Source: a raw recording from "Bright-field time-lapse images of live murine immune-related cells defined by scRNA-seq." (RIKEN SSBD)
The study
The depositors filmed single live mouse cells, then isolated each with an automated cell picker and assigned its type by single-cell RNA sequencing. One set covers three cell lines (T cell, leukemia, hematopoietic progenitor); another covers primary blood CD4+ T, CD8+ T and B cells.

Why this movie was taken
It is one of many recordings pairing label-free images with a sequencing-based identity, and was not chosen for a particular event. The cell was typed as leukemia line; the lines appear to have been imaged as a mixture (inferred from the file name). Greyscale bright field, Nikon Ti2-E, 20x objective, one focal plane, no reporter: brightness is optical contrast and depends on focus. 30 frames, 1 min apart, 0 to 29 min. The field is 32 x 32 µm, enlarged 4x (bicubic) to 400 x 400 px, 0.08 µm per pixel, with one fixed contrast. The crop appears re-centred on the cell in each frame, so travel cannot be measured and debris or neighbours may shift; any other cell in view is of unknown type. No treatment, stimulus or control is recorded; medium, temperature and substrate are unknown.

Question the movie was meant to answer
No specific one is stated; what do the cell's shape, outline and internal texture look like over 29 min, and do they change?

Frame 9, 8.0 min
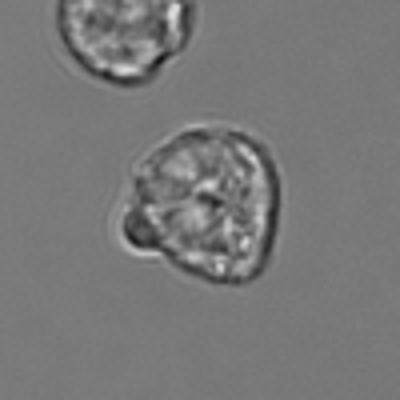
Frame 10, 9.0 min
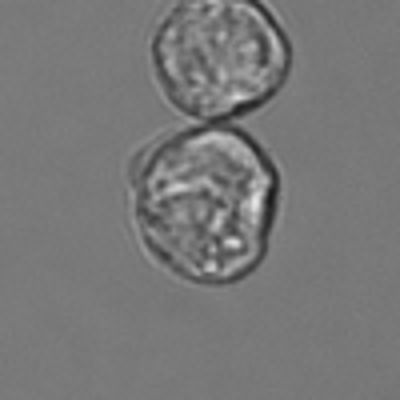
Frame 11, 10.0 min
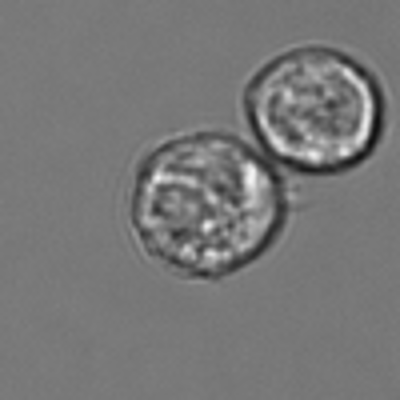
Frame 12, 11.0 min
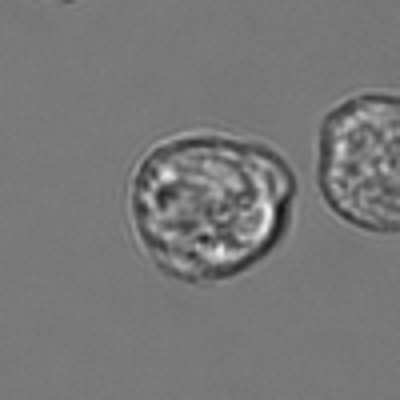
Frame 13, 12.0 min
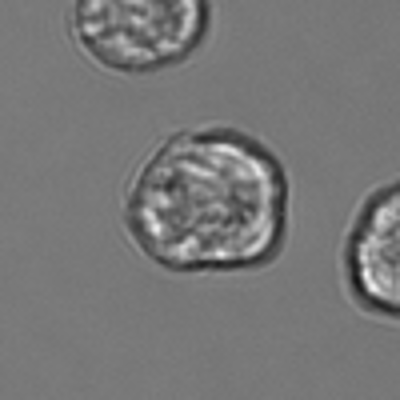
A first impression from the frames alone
Successive neighbours follow nearly the same curved path round the subject, as if carried by a common stream. The first neighbour enters at 7 min, touches the subject at 9 min, slides round one side and leaves the view by about 13 min. A second appears at almost the same entry point at 11 min, reaches a similar position at 12 min and touches near the same place at 13 min, about 4 min behind. After a pause, cells then leave by the same side at 16 to 18 min. Most steps are roughly 7 to 10 µm per minute, and the movers are round or lumpy with no clear front. The notes treated crawling and drift as about equal. Repeated same-handed paths by cells without fronts favour flow or convection bending past an attached subject, or cells following a shared cue or trail. Unequal steps at 13 to 14 min mean flow cannot explain everything.

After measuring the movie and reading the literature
Neighbouring cells pass on nearly the same path
In one movie, at least two neighbouring cells really did move, mostly at about 6 to 9 micrometres per minute, along nearly the same track past an almost stationary leukemia cell, but whether moving liquid carried them or they crawled cannot be told from these images.

First, what is missing: the tests that would separate flow from crawling, tracks of all cells and of debris in the uncropped field, cannot be run here. Debris detection failed its own control. The cause therefore remains open.

What is seen is one movie in which three neighbours of unknown type pass a leukemia-line cell. The crop follows the subject, so it might have been the subject that moved. A faint fixed background pattern answers this. Its shift is clear in every frame, closes to at worst about 0.6 um and is lost when a frame is flipped. From 8 to 18 min the crop moved 2.4 um net, while the neighbours moved mostly 6-9 um per minute. Cropping could have produced the apparent motion only if the pattern belongs to the camera and the subject cancelled a stage drift; enlargement and fixed contrast do not move cells.

Two of three neighbours share a path. The first touches the subject at 9-10 min and its heading turns from 27 to 70 degrees. The second enters at nearly the same place four minutes later and stays within 1.5 um of that path. Much of this match is forced, because a cell touching that side of the subject must lie within about 2 um of the path. The entry is the independent agreement. The exit at 16-17 min also fits, but the identity of that cell is inferred. The third neighbour arrives 8.5 um off the path.

Passive carriage of loosely attached cells past an attached one is slightly preferred (0.45). The first neighbour has no visible front, while 32 of 32 fast steps in two crawling leukemia movies had axis ratios of 0.49-0.87. But the first neighbour's own ratios, 0.84-0.92, overlap that range and those of the others, 0.73-0.85, lie within it. The second cell also moves back 2.2 um while touching, and it and the third then move at 18 and 65 degrees, so uniform flow fails unless cells stick to the subject. Crawling (0.42) fits the speed, since a leukemia cell of plate 13 crawls at a median of 8.3 um/min. Trail following (0.05-0.06) has no test with two cells.

None of five other movies showed a passing neighbour in the frames viewed. The record is silent. Free floating of suspension cells in live imaging is already described (PMC6706139); what is left is a small instance of two cells on nearly one path.

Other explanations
1) Active crawling by neighbours of an unknown line, guided round the subject by contact: about 0.42. For: leukemia cells of plate13_57 crawl at a median 8.3 um/min, the same speed; N2 and N3 are deformed and lumpy, with shapes in the crawlers' range; unequal and reversed steps. Against: no visible front or tail on N1; two cells share an entry point and direction.
2) Following a predecessor's trail or a shared cue: about 0.06. For: N2 enters within 1.5 um of N1's path. Against: N3 enters 8.5 um away; contact geometry alone places touching cells on the path; 2 of 3 cells cannot show following.
3) Crop or stage artefact (subject moves, neighbours still): about 0.04. Against: checks. It survives only if the pattern belongs to the camera and the stage drifted while the subject cancelled the drift.
4) Cluster of neighbours attached to each other, or another cause: about 0.03. N2 and N3 touch at 15 min; N1 was alone.

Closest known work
Nearest opened: PMC6706139 (passages read): suspension (Jurkat) cells without an agarose pad float freely through the dish and leave the field. Same: passive movement of blood-lineage suspension cells during live imaging. Differs: no repeated path, obstacle or speeds. Left as new: only that two cells took nearly one path past a third.
PMC9763939 (passages read): amoeboid migration of human B-cell leukemia and lymphoma lines under agarose. Same: leukemic cell motility, the crawling rival. Differs: confined, no passing on a shared path reported in the passages read.
PMC11520405 (not opened, abstract opening only): says immune cells migrate at above 10 um/min, so speed alone fits crawling.
PMC11355451 (not opened): stage-drift alignment without fiducials, related to the correction used.
PMC7644619 (not opened): laser-driven thermal convection moves beads and Jurkat cells; very different set-up.

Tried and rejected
My first draft put passive carriage at 0.55 because N1 looked round; the ellipse fits overlap with crawlers, so I lowered it. Its use of N2's close match to N1's path was also too strong, since contact geometry gives most of it. Debris as flow tracers: the first version masked visible specks, the second mainly found cell fragments; no evidence either way. Net displacement of plates 11 and 13 in a check includes weak registrations; a check uses only peak ratios above 2. Watershed axis ratios are biased by contact and edges. The high-gain view saturated. Searches on drift and trail following gave nothing closer.

